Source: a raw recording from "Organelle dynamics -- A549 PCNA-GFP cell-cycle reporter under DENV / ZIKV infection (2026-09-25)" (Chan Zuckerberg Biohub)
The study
Live A549 human lung adenocarcinoma cells, endogenously tagged with PCNA-GFP, were left uninfected (well C2) or infected with dengue (C3) or Zika virus (C4), both at MOI 5, and filmed on the mantis correlative label-free and light-sheet microscope. 33 fields were filmed per condition; 70,000 cells were seeded per well.

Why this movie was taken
It is one of many fields collected to follow cells and their cell cycle under infection; it was not chosen for what it shows and may be uneventful. This field is from the Zika well. Left panel: PCNA-GFP fluorescence (white), a reporter of S-phase DNA replication foci; an archive projection that may not span the full cell depth, gamma 0.55, brightest parts may saturate. Right panel: label-free phase of the same field, one plane. No channel reports which cells are infected. 91 frames, 30 min apart, from 3 h to 48 h after infection; virus was added before filming. 0.227 µm per pixel. No correction for bleaching, drift or focus. Fields of one well can overlap, so they are not independent replicates.

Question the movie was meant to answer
None is stated for this field. In general, how do PCNA signal, cell-cycle behaviour and cell morphology behave over time in the Zika-exposed well, compared with the uninfected and dengue wells?

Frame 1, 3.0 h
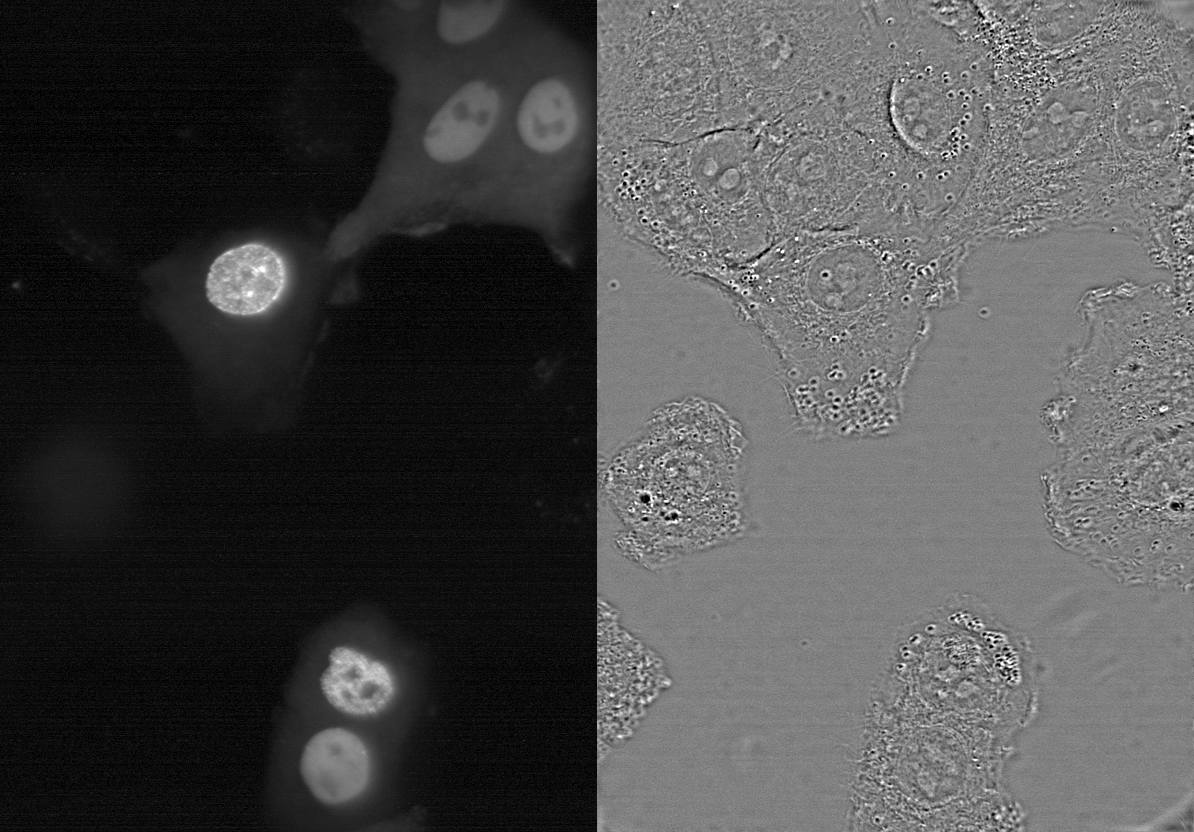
These A549 lung carcinoma cells are adherent epithelial cells cycling out of step with one another. PCNA, the sliding clamp that holds DNA polymerase on its template, reports each cell's phase. It is diffuse in the nucleus and excluded from nucleoli in G1 and G2, and it gathers into foci at replication sites in S. Those foci normally progress from fine and scattered, through rims around the nuclear edge and nucleoli, to a few large late clusters.

Zika virus copies its RNA on remodelled ER membranes in the cytoplasm, so the film asks whether infection alters this progression, division or survival. At 3 h, entry and early translation are probably under way at most, and nothing here identifies an infected cell.

The cells look healthy: spread, with clear nucleoli and thin ruffled margins facing open substrate. The wedge-shaped cell at the island's edge is replicating DNA, with dense foci, a peripheral rim and a few larger spots suggesting mid S. One of the lower pair also has coarsely textured PCNA, probably S phase, while its neighbour's is smooth, as in the upper island, fitting G1 or G2. Many cells visible in phase show little or no PCNA-GFP, probably because tagging or expression is uneven, so their cycle stage cannot be read. Vesicles or droplets already crowd some cells, so later vacuoles need not be viral.

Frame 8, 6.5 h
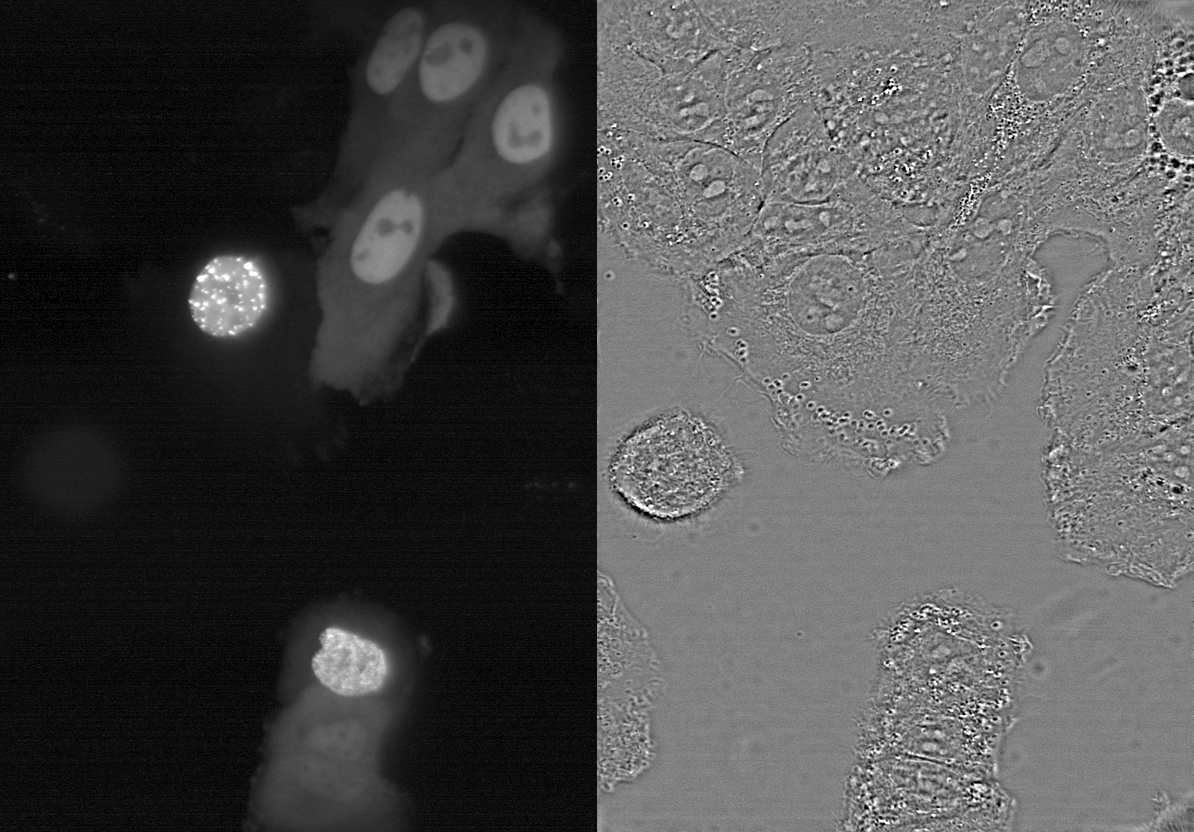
Zika-exposed cells keep replicating DNA and dividing normally. The wedge cell moves from mid to late S: its dense foci coarsen, then by 6.5 h resolve into separate bright spots on a diffuse background, as fewer, clustered domains, probably heterochromatin, finish replicating. Its lower neighbour is still in S, now with finely punctate PCNA.

The smooth-nucleus cell beside it was in G2, since it divided between 4 and 5 h. Its daughters first hold PCNA throughout the cell, because mitosis breaks down the nuclear envelope, and their reforming nuclei have regained only a faint signal. Untagged cells divide too: rounded cells in the island and at the right-hand edge give way to paired daughters.

One island cell rounds up by 4.5 h, then at 5.5 h pinches into a figure of eight covered in blebs. By 6.5 h it has flattened, with its droplets parted into two groups. This fits the cortical blebbing of mitotic exit and cytokinesis rather than apoptosis. The isolated cell has also rounded, cause unclear. A PCNA-diffuse cell crawls forward beside the wedge cell behind a broadening lamella. None of this is specific to infection.

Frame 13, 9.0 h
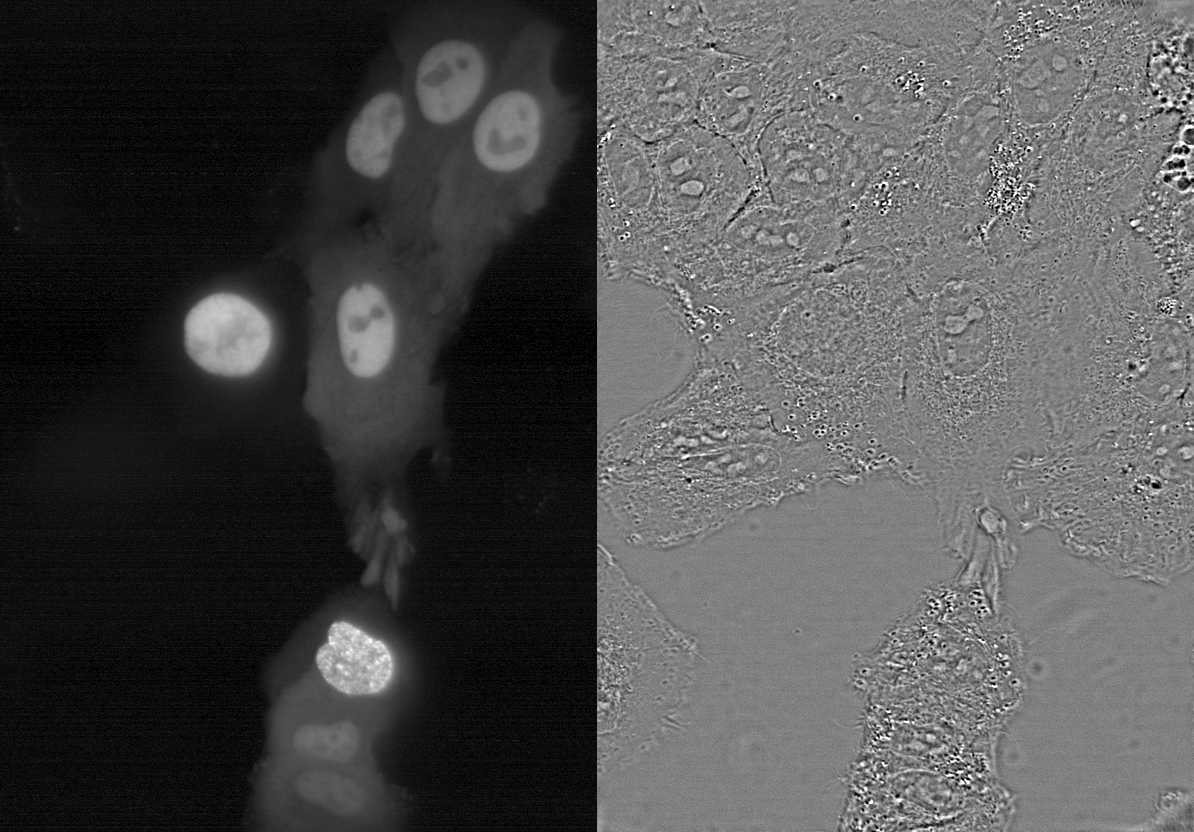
The wedge cell finishes replicating its DNA and moves through G2 toward mitosis. Its late-S foci are almost gone by 7 h, as PCNA is unloaded from completed replication sites and spreads through the nucleus, leaving nucleoli dark. By 9 h the nucleus has enlarged and its nucleoli are fading in both PCNA and phase, suggesting prophase nucleolar disassembly. PCNA is still confined to the nucleus, so the envelope is probably intact.

The isolated rounded cell was in mitosis, resolving the earlier uncertainty: it cleaves at 7 h, and its daughters flatten and join the island. The lower pair's G1 daughters steadily regain nuclear PCNA, while their neighbour remains in S. One upper-island nucleus turns mottled at 9 h, possibly early S.

The migrating cell pushes a ruffling lamella across the gap until its narrow, folded tip reaches the lower group, probably actin-driven. Zika exposure has not visibly blocked S completion or division here.

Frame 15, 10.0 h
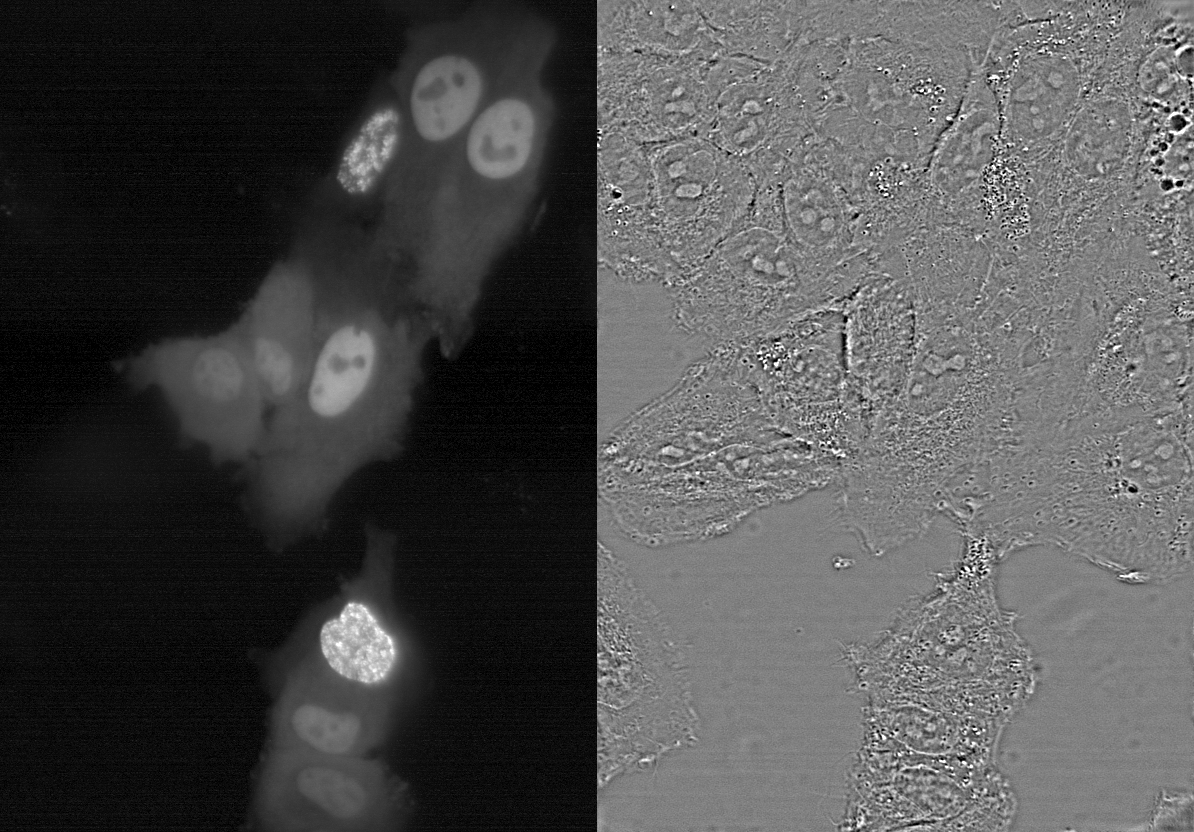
The wedge cell completes mitosis, confirming the earlier prophase reading. By 9.5 h it is a sphere held by short retraction fibres, and PCNA fills it evenly, showing that the nuclear envelope has broken down. By 10 h two daughters are flattening along a straight shared border, with faint PCNA returning to their nuclei, presumably by import through rebuilt envelopes. Having lost its late-S foci by about 7 h, this cell spent roughly 2 to 2.5 h in G2, and its division was quick, with no sign of mitotic arrest.

The mottled upper-island nucleus has entered S: discrete PCNA foci appear by 9.5 h and sharpen by 10 h, as clamps load at newly active replication sites. Its two neighbours remain diffuse, while the lower S-phase cell keeps replicating.

The migrating cell withdraws its narrow tip and sends a ruffled lamella toward the dividing cell's side, perhaps exploiting space freed by rounding. The lower S-phase cell extends a process into the gap.

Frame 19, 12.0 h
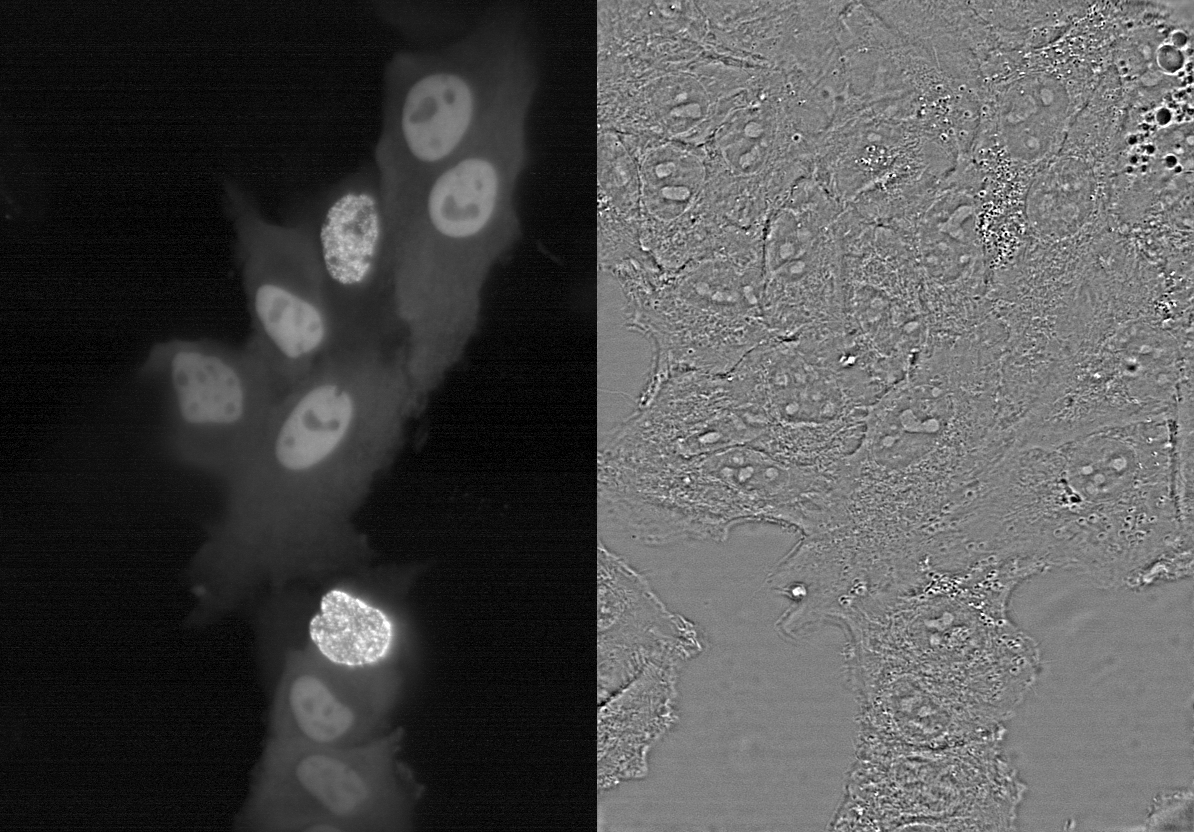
The wedge cell's daughters rebuild interphase nuclei and enter G1. PCNA leaves the cytoplasm and concentrates in both nuclei, mostly by 10.5 to 11 h, probably through importin-driven uptake. Several small, PCNA-poor nucleoli reappear as ribosome production presumably restarts. PCNA stays diffuse, so neither daughter is replicating. One daughter, with the brighter nucleus, moves toward the upper S-phase cell and extends a pointed process; its sister stays nearer the island's edge.

The upper cell advances through S: its foci become denser and fill a broader, rounder nucleus. The lower S-phase cell now shows a bright peripheral rim around its dense foci, suggesting that replication has reached nuclear-edge chromatin, as in mid S. Its lower neighbours remain diffuse.

The migrating cell pushes its lamella into the gap; the tip curls into a ruffle at 11 h, then flattens against the lower group, broadening the bridge to the island. The vacuolated cell at the island's edge has some larger vacuoles, but similar ones were present earlier, so infection cannot be inferred.

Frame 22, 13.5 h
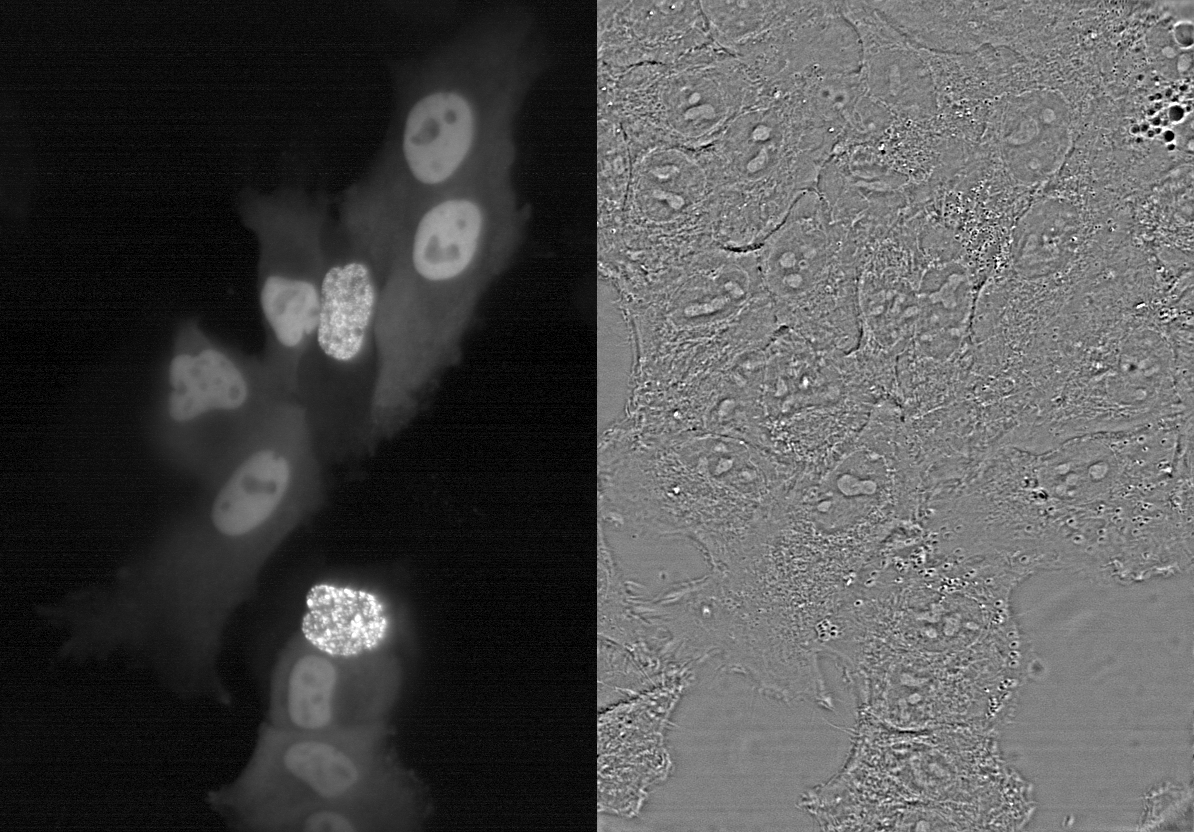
The lower S-phase cell is moving from mid toward late S. Its dense PCNA foci and bright peripheral rim give way to coarser, brighter clusters both at the nuclear edge and inside the nucleus, probably as forks merge and grouped heterochromatic domains replicate. The upper S-phase cell, whose foci first sharpened at about 9.5 to 10 h, is earlier in the sequence: its nucleus is still filled with many small foci, now slightly more distinct. Both cells are therefore still progressing through S in the Zika well, although neither is known to be infected.

The wedge cell's daughters keep PCNA diffuse, as expected in G1. The brighter nucleus now abuts the upper S-phase nucleus, and its sister's becomes indented, probably from cytoskeletal or neighbour forces as they crowd and move.

The migrating cell turns away from the lower group. It throws a folded ruffle into the gap by 13 h, then spreads a spiky lamella to the cell across it, and its nucleus follows, suggesting actin-driven protrusion coupled to forward movement of the cell body.

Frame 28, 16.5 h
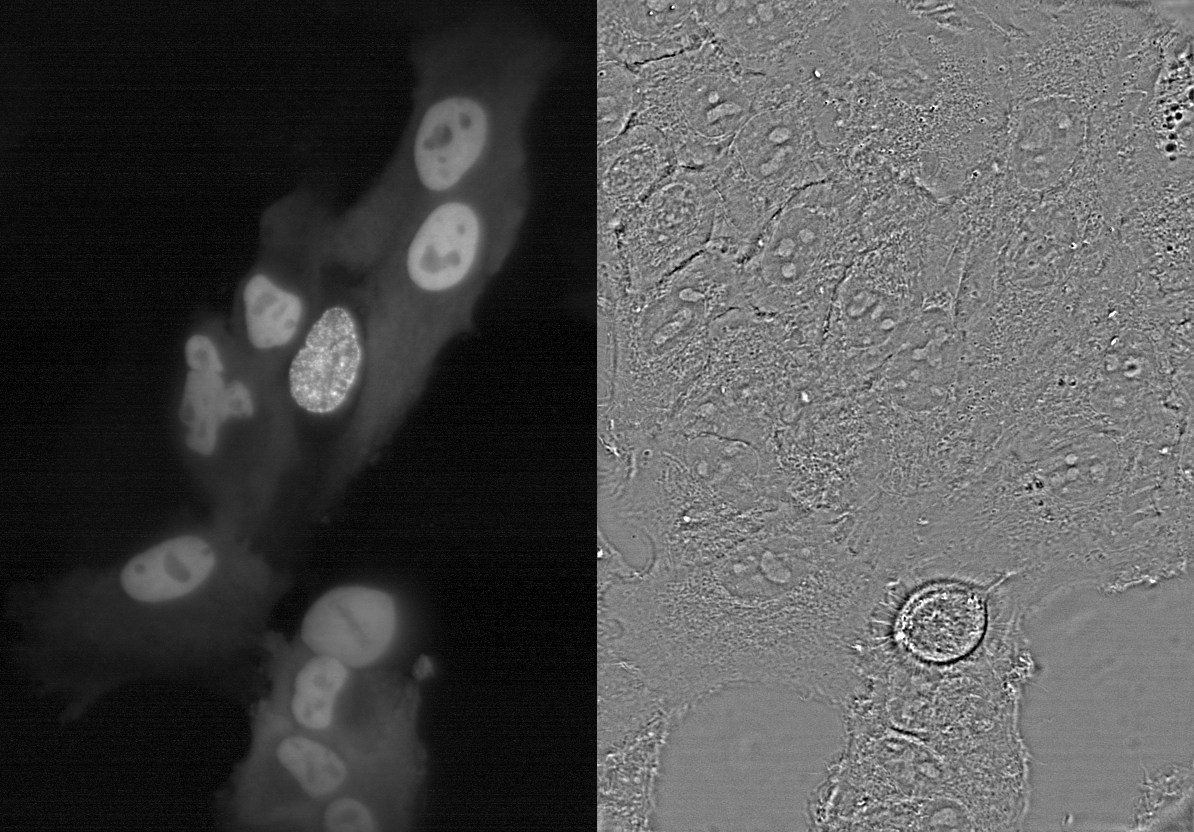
The lower S-phase cell finishes replication and enters mitosis. Its PCNA gathers into a few large late-S clusters by 14.5 h, then is almost entirely diffuse by 15 h, with only a couple of small spots left, as clamps are unloaded. After only about 1 to 1.5 h of apparent G2, at 16.5 h it is a sphere held by retraction fibres. PCNA fills the cell, so the envelope has broken down, except for a dark central bar, probably the metaphase plate seen edge-on. As it already held S-phase foci at 3 h, its S phase lasted at least 11 to 12 h.

The upper cell remains in S with a larger nucleus. An untagged island cell divides at 16 h.

The wedge cell's edge-side daughter becomes deeply lobed, with one bud nearly pinched off, while retaining nuclear PCNA. Mechanical squeezing or weak lamina could explain this; in other work Zika infection alters nuclear pore proteins (PMC7354628), but infection here is unproven. The migrating cell crawls away from the island, its nucleus following its lamella.

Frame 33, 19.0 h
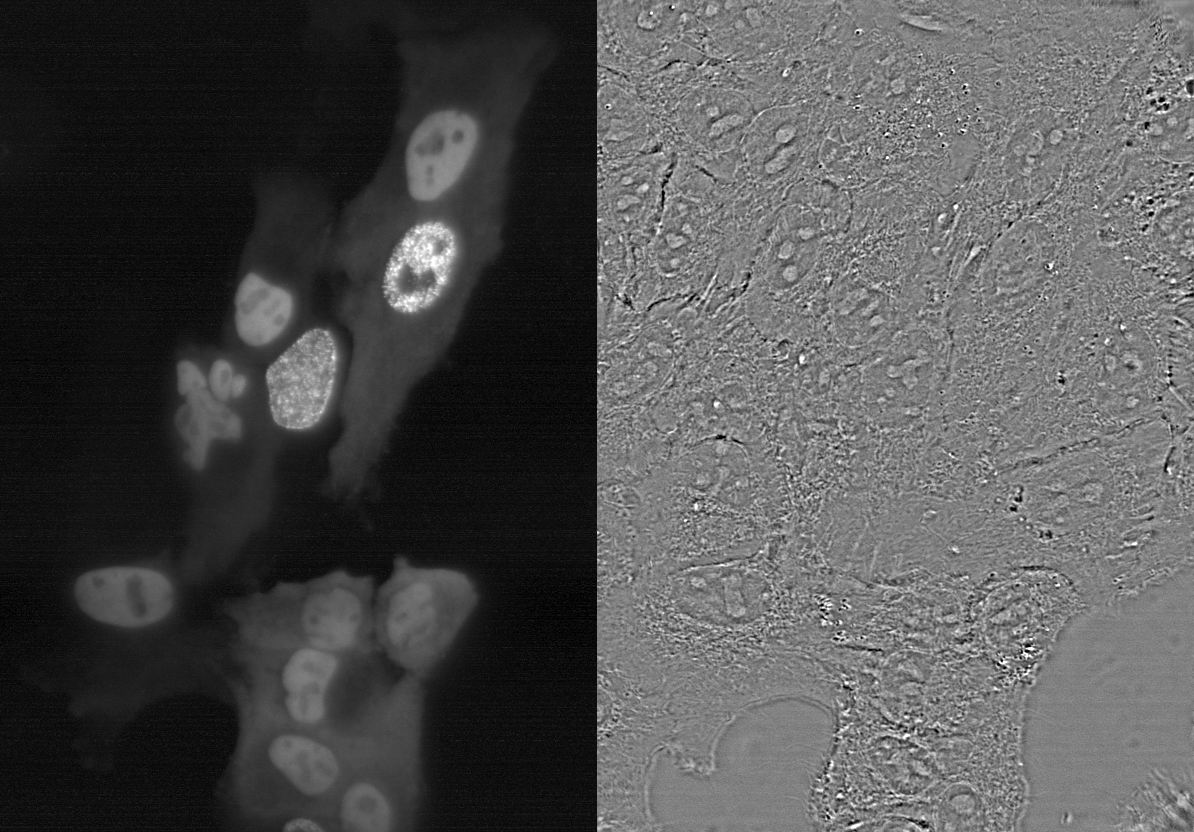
A diffuse upper-island nucleus switches on DNA replication, while the lower mitosis finishes without visible delay. The island nucleus is smooth through 17 h and faintly textured at 17.5 h. By 18 h its PCNA is in bright foci around dark nucleoli on a dimmer background, as the soluble pool loads onto DNA. This is most likely S entry, though PCNA also loads during repair. The older S-phase cell still replicates about 9.5 h after its foci appeared, with a more marked rim by 19 h, suggesting mid S.

The metaphase cell has split by 17 h, and its daughters spread by 17.5 h, supporting the metaphase-plate reading. Their nuclei are visible from 18 h, yet much PCNA remains cytoplasmic at 19 h, slower clearance than in the wedge cell's daughters.

The edge-side daughter's nucleus becomes more lobed, with nearly separate parts. It retains PCNA, so its envelope is probably largely sealed; mechanical strain or faulty lamina could contribute. The cause remains unproven.

